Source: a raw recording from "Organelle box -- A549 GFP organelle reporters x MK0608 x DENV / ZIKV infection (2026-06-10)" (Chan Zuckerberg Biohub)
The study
Live A549 human lung adenocarcinoma cells carry one GFP organelle marker and one mCherry virus reporter. Wells combine MK-0608 (blocks viral genome replication) or DMSO vehicle with infection or no infection. The collection lets organelles and reporter be compared across these arms.

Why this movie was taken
It is one field of the uninfected, drug-treated control (MK-0608, 30 µM); fields of one well may overlap and are not independent replicates. Top left: GFP-SEC61B, an endoplasmic reticulum marker (maximum projection, perhaps not the cells' whole depth). Top right: label-free phase, one plane. Bottom left: mCherry pAL40, a DENV infection sensor; from general knowledge, not the record, such sensors are ER-anchored and enter the nucleus once cut by viral protease. Bottom right: merge, GFP green, mCherry magenta. Spinning-disk confocal, 0.352 µm per pixel. Only 4 frames, at 0, 6, 12 and 18 h after the first, so cells can move, divide or detach unseen. Fluorescence has gamma 0.7 and fixed contrast, and the brightest parts can saturate; bleaching, drift and focus are uncorrected.

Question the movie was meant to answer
In uninfected cells given MK-0608, how do the ER marker, the sensor's location and brightness, and the cells' number and shape compare over 18 h, and does anything change?

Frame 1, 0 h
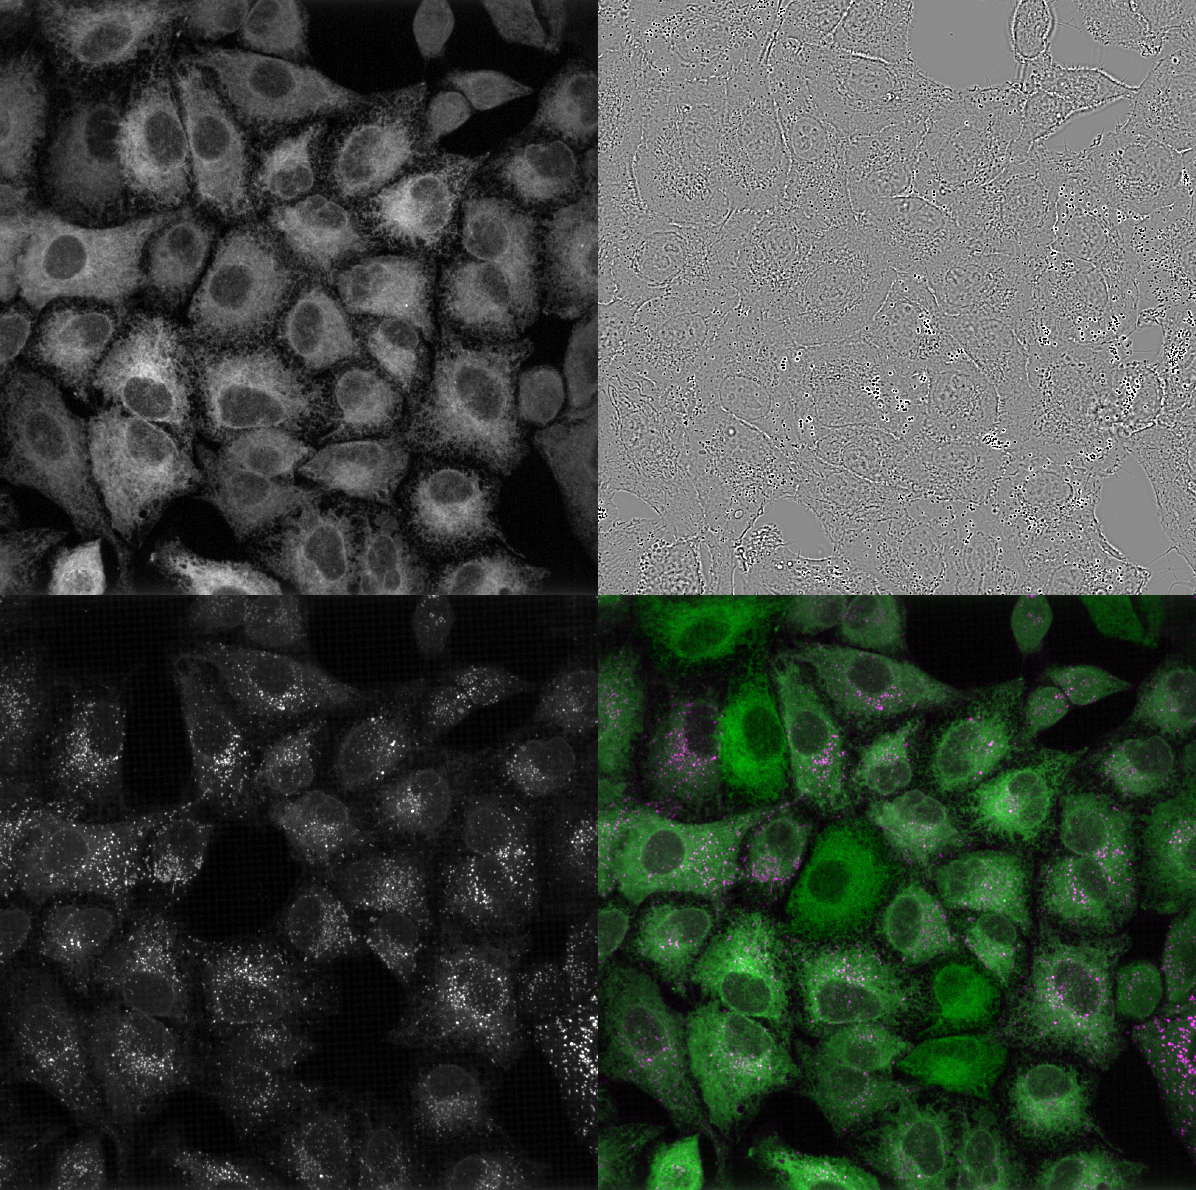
These A549 cells form a nearly confluent, spread epithelial sheet with open gaps over about 9% of the field, and they show an intact ER and no sign of sensor activation. SEC61B belongs to the translocon through which new secretory and membrane proteins enter the ER. GFP-SEC61B accordingly outlines many nuclei, is dense around them where the ER is thick, and thins into a lacy network at the cell margins. Several of these outlined nuclei are already notched or lobed, and one cell near the lower edge has small satellite compartments beside its nucleus, so irregular nuclei belong to the starting state.

The DENV sensor should stay on ER membranes until viral protease cuts it and frees mCherry to enter the nucleus. Here most cells hold it in cytoplasmic puncta, often clustered beside the nucleus, over a faint haze and nuclear rim, while nuclei stay comparatively dark. The puncta are probably sensor aggregates or mCherry accumulated in lysosomes, where mCherry-type proteins keep fluorescing [PMC3931630]; no lysosomal marker tests this. Several cells have ER marker but almost no sensor and cannot report cleavage, while a cell at the right edge has the brightest, coarsest puncta and little ER marker, so both transgenes are expressed as a mosaic.

MK-0608, a nucleoside analogue, targets the viral polymerase, and no virus was added. This arm therefore asks whether drug, culture time or imaging alone alters the ER, sensor or growth. Phase shows flat cells, some with clustered refractile granules, perhaps lipid droplets or vesicles, and no widespread rounding. The interval since dosing is not given, so this is a starting reference, not necessarily an untreated state.

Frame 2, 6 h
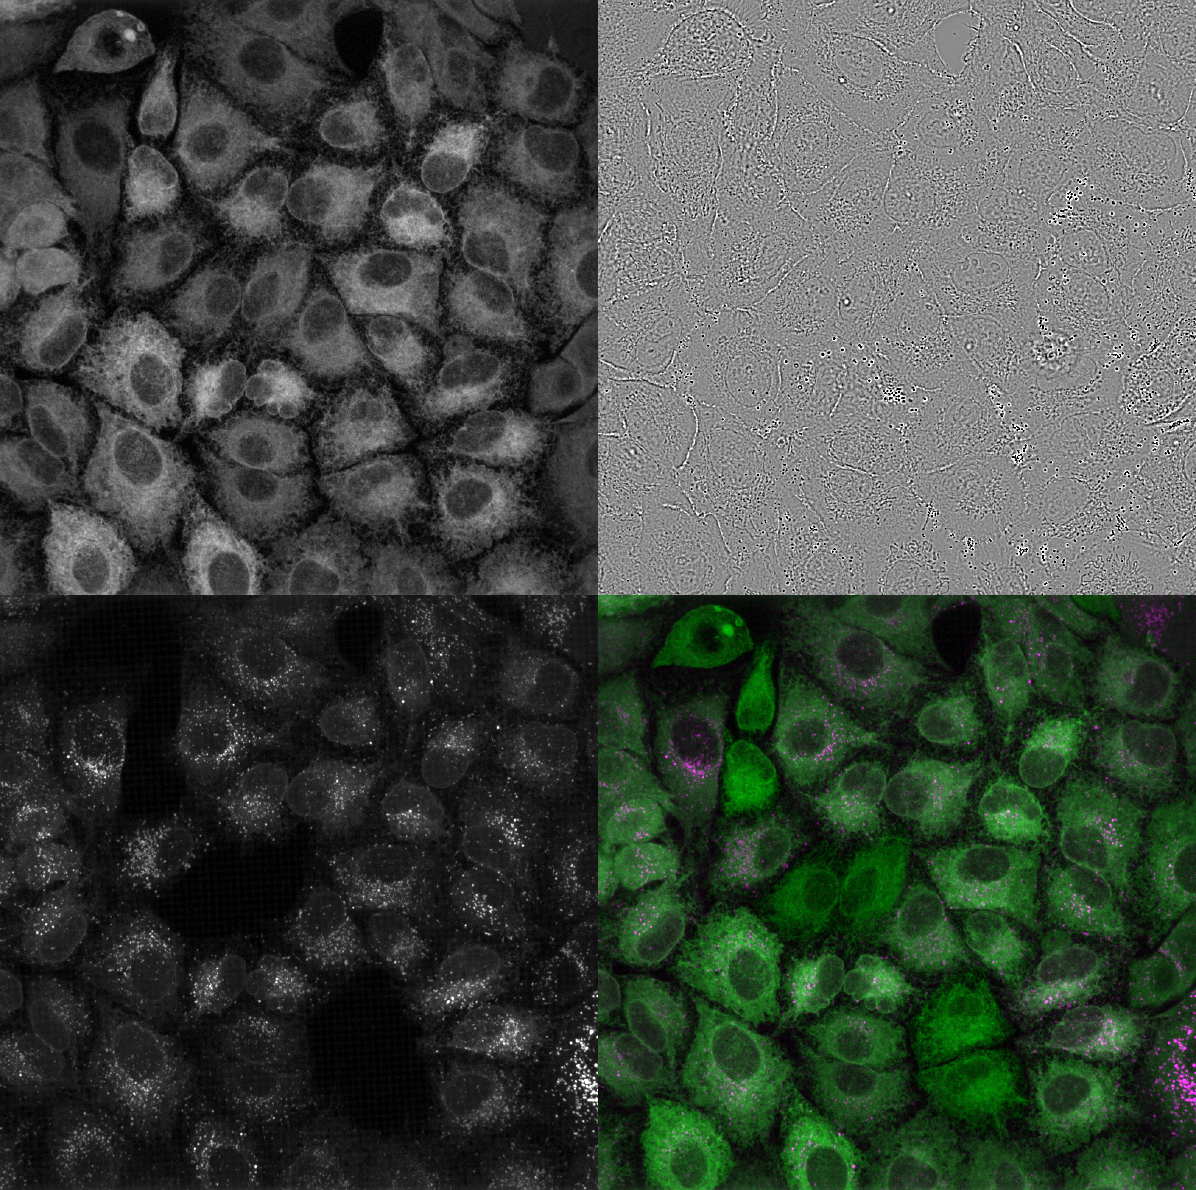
The uninfected sheet keeps growing under MK-0608: cells have spread into most of the gaps, so open space falls from about 9% to 1% of the field, with one small opening left near the upper edge, and division has probably added cells. A single sensor-negative cell near the centre is replaced by two smaller adjoining sensor-negative cells, and another toward the upper left by two slender ones, best explained as daughters inheriting low expression, though mitosis itself fell between frames. Below the central pair, where one broad cell lay, two compact cells now face each other. GFP-SEC61B outlines lobed nuclei and small satellite compartments in them, most clearly in one, suggesting recent mitotic exit with uneven envelope reassembly or micronuclei; without a DNA marker this is a guess, and similar nuclei were already present at 0 h.

The ER otherwise remains a dense perinuclear network with lacy margins. One sensor-negative cell at the upper edge, flat and reticular at 0 h, has rounded up; its ER is now smooth and cleared from a dark core that lacks a nuclear rim, with a few bright ER-marker globules. It is probably entering mitosis. Rounded cells with such globules also occur in the vehicle wells of this collection, so they need not reflect the drug, though one frame cannot exclude injury.

The sensor stays in juxtanuclear puncta while nuclei remain comparatively dark, so nothing indicates cleavage, as expected without viral protease.

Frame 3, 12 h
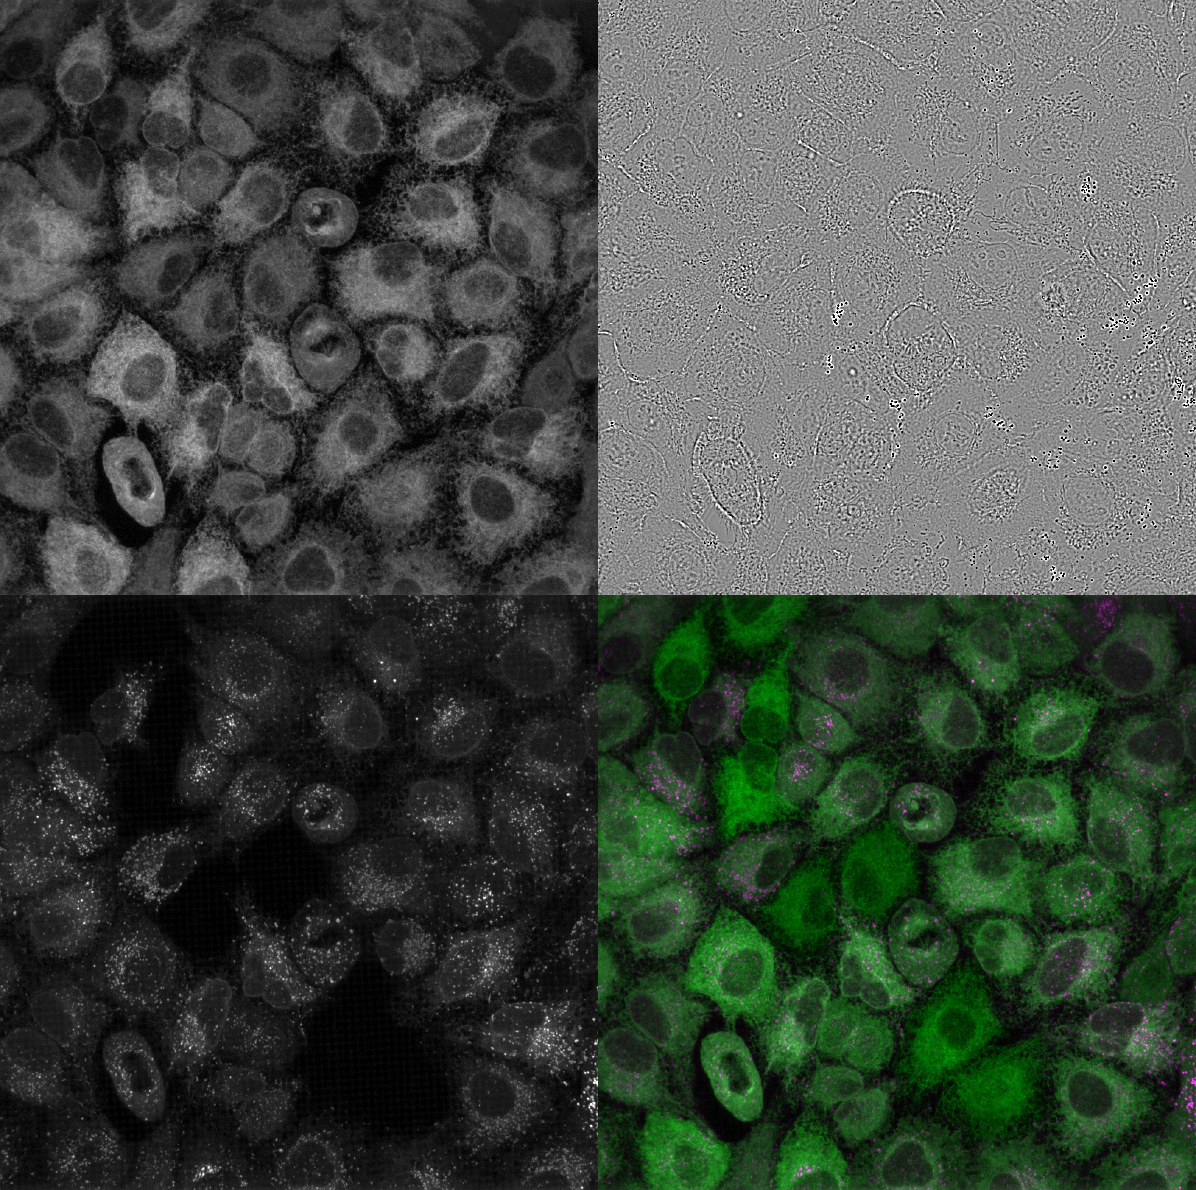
The sheet is actively proliferating at 12 h, with mitosis now caught directly. Three cells have rounded up with smooth borders, two near the centre and one at lower left that has pulled away from its neighbours. They have lost the ordinary nuclear outline, and GFP-SEC61B surrounds an irregular or slot-like dark core, probably unlabelled condensed chromosomes and spindle, which lie in a zone that excludes ER in other cells carrying this marker [PMC9066052]. Their smooth, unblebbed outlines argue against death, though the exact mitotic stage is uncertain without a DNA marker.

Small adjoining pairs replace single cells at several sites, consistent with completed divisions, and the upper gap has closed. The rounded, globule-bearing cell of 6 h is gone; two flat sensor-negative cells with ordinary nuclei and reticular ER now occupy its place, so it probably divided rather than died. MK-0608 therefore has not stopped division here, though only a counted vehicle comparison could show slowing.

The two lobed-nucleus cells probably persist, so lasting nuclear irregularity now seems likelier than brief envelope reassembly.

Interphase ER remains reticular and sensor puncta remain cytoplasmic. In mitotic cells the puncta scatter around the core, a cell-cycle rearrangement rather than evidence of cleavage.

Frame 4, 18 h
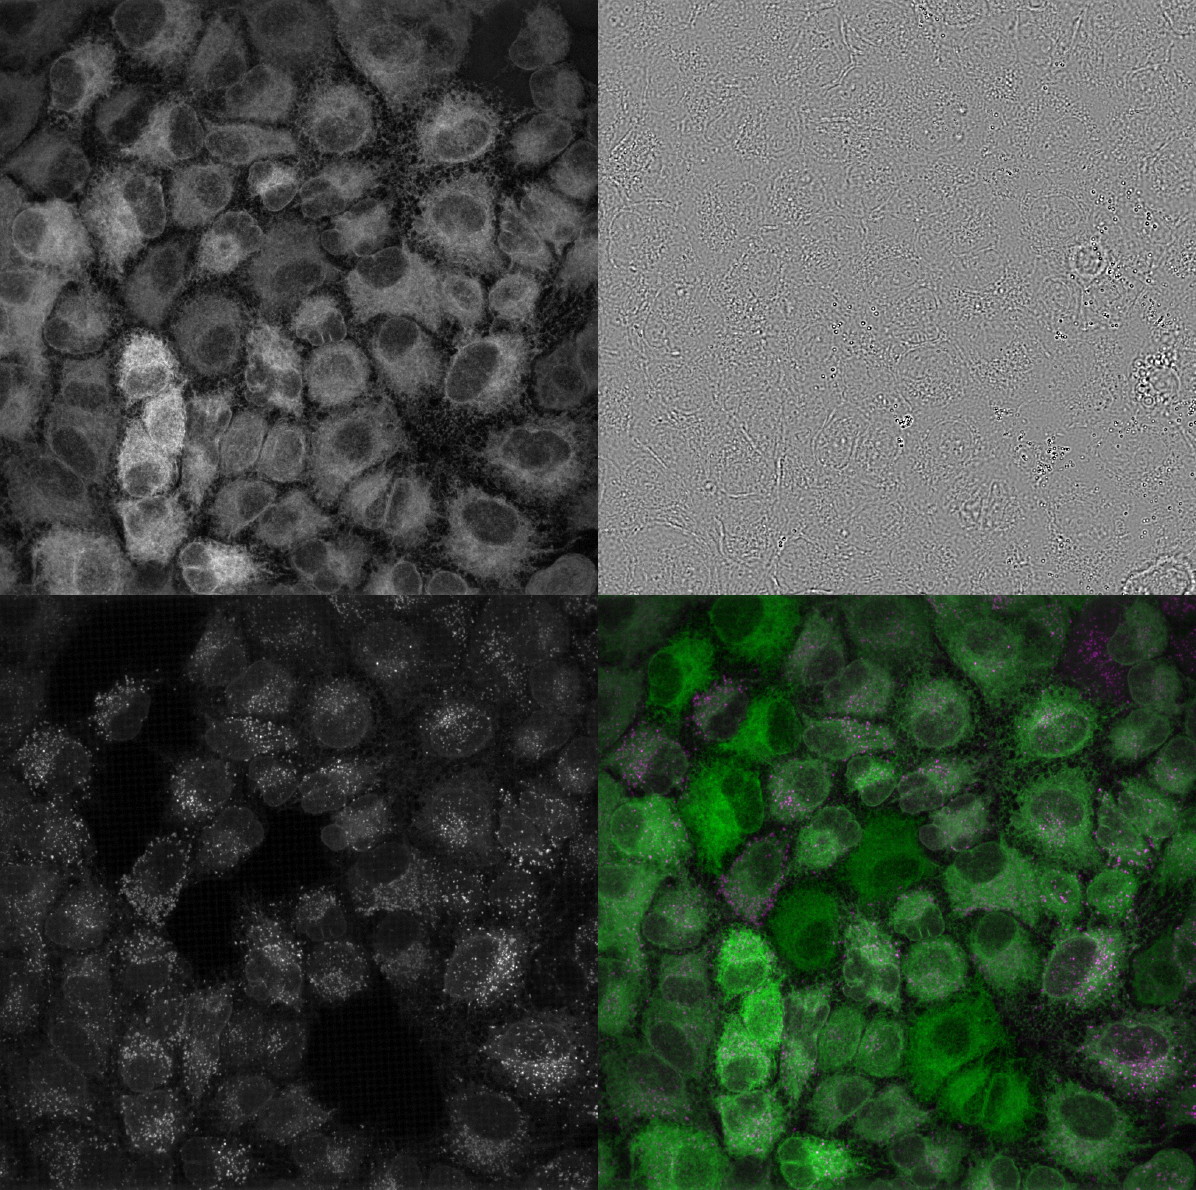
The uninfected sheet has completed more divisions and packs tighter. The three mitotic cells are gone, and at lower left the detached rounded cell and the ER-bright cell above it have given way to four compact, ER-bright cells. The lower two carry nearly equal sensor, and the upper two about a third less on average, so each parent probably divided and passed on roughly its own expression level. The central mitotic cells also probably left small daughters, and a sensor-negative cell below them is now two cells pressed along a straight border. Sensor-negative cells act as a natural lineage label: five in three patches at 0 h have become nine in the same patches, a rise that fits about one division per cell per day, though the sample is small. A smooth, rounded cell at the lower right corner may be the next to divide.

Interphase ER is again reticular, with the extra brightness at lower left probably marker packed into small, thick daughters rather than ER stress. Several nuclei are lobed or cleft, with ER marker lining the folds, perhaps from faulty segregation. Similar nuclei occur at 0 h and in the uninfected vehicle fields, so the trait is not specific to MK-0608; whether the drug changes its frequency was not counted.

Sensor puncta stay cytoplasmic and nuclei comparatively dark, whereas in an infected vehicle field mCherry fills most nuclei by this time. Over 18 h, the clear change is therefore proliferation and crowding, not sensor activation.

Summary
These A549 cells form an epithelial sheet that remodels its ER through the cell cycle while the virus sensor stays uncleaved. SEC61B marks the translocon membrane where secretory and membrane proteins enter the ER. The sensor should release mCherry to nuclei only after viral protease cuts it, as in a related ER-anchored reporter [PMC9640912], and no virus was added. At 0 h the sheet is nearly confluent, with reticular ER, mostly cytoplasmic, punctate sensor and some nuclei already lobed. By 6 h spreading has closed most gaps, two sensor-negative cells are replaced by adjoining pairs, probably daughters, and a third has rounded up, probably for mitosis. At 12 h a sensor-negative pair occupies its place, and three other rounded cells show mitosis directly: ER marker surrounds dark cores, probably chromosomes and spindle, and puncta scatter. By 18 h they have given way to interphase cells, including compact ER-bright daughters at lower left, and the sheet is crowded. MK-0608, expected to act on viral polymerase, did not prevent division here.

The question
The ER network, sensor location and overall epithelial character persist, while cells become more numerous, smaller and more crowded. By eye they rise from about 50 to about 70; migration and field edges blur this count, but traceable sensor-negative cells rise from five to nine. Open space falls from about 9% of the field to almost none. All four frames show reticular interphase ER and cytoplasmic puncta beside comparatively dark nuclei; an infected vehicle field in the same collection shows mCherry filling most nuclei by 18 h, so this absence is informative. Mean sensor signal over the field stays within about 10%, but the brightest puncta dim by about 40%. Vehicle fields and another field of this well show the same trend more weakly (20–30%), so it is not specific to the drug; bleaching, focus, dilution by division and the loss of one very bright edge cell are not separable. Weak, defocused phase contrast at 18 h limits finer reading. The movie answers partly: it shows stability and proliferation. Uninfected vehicle fields look alike in ER texture, mitosis and crowding, but a small drug effect on growth would need counts across independent wells.

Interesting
First, several cells have lobed or cleft nuclei with ER marker lining the folds, clearest in the 6 h pair and at 18 h. They are present at 0 h and in vehicle fields, so MK-0608 is not required; faulty segregation, crowding or A549 background could cause them. The shapes are fairly certain, the cause is not. Blinded scoring with a DNA and lamin marker, with and without drug, would test whether the drug alters their frequency.

Second, sensor-negative cells remain in local patches through division, suggesting heritable transgene loss or silencing. Inheritance is likely, the mechanism unknown. Lineage tracking, sorting and genomic PCR would distinguish loss from silencing, and show how many cells cannot report infection.

Third, the sensor is far more punctate than SEC61B, and its puncta disperse in mitotic cells but often cluster beside interphase nuclei. They may be lysosomes or endosomes regaining microtubule-based positioning, or aggregates. The redistribution is moderately certain, the identity a guess. LAMP1 colocalization, frequent imaging and brief nocodazole treatment would test this.

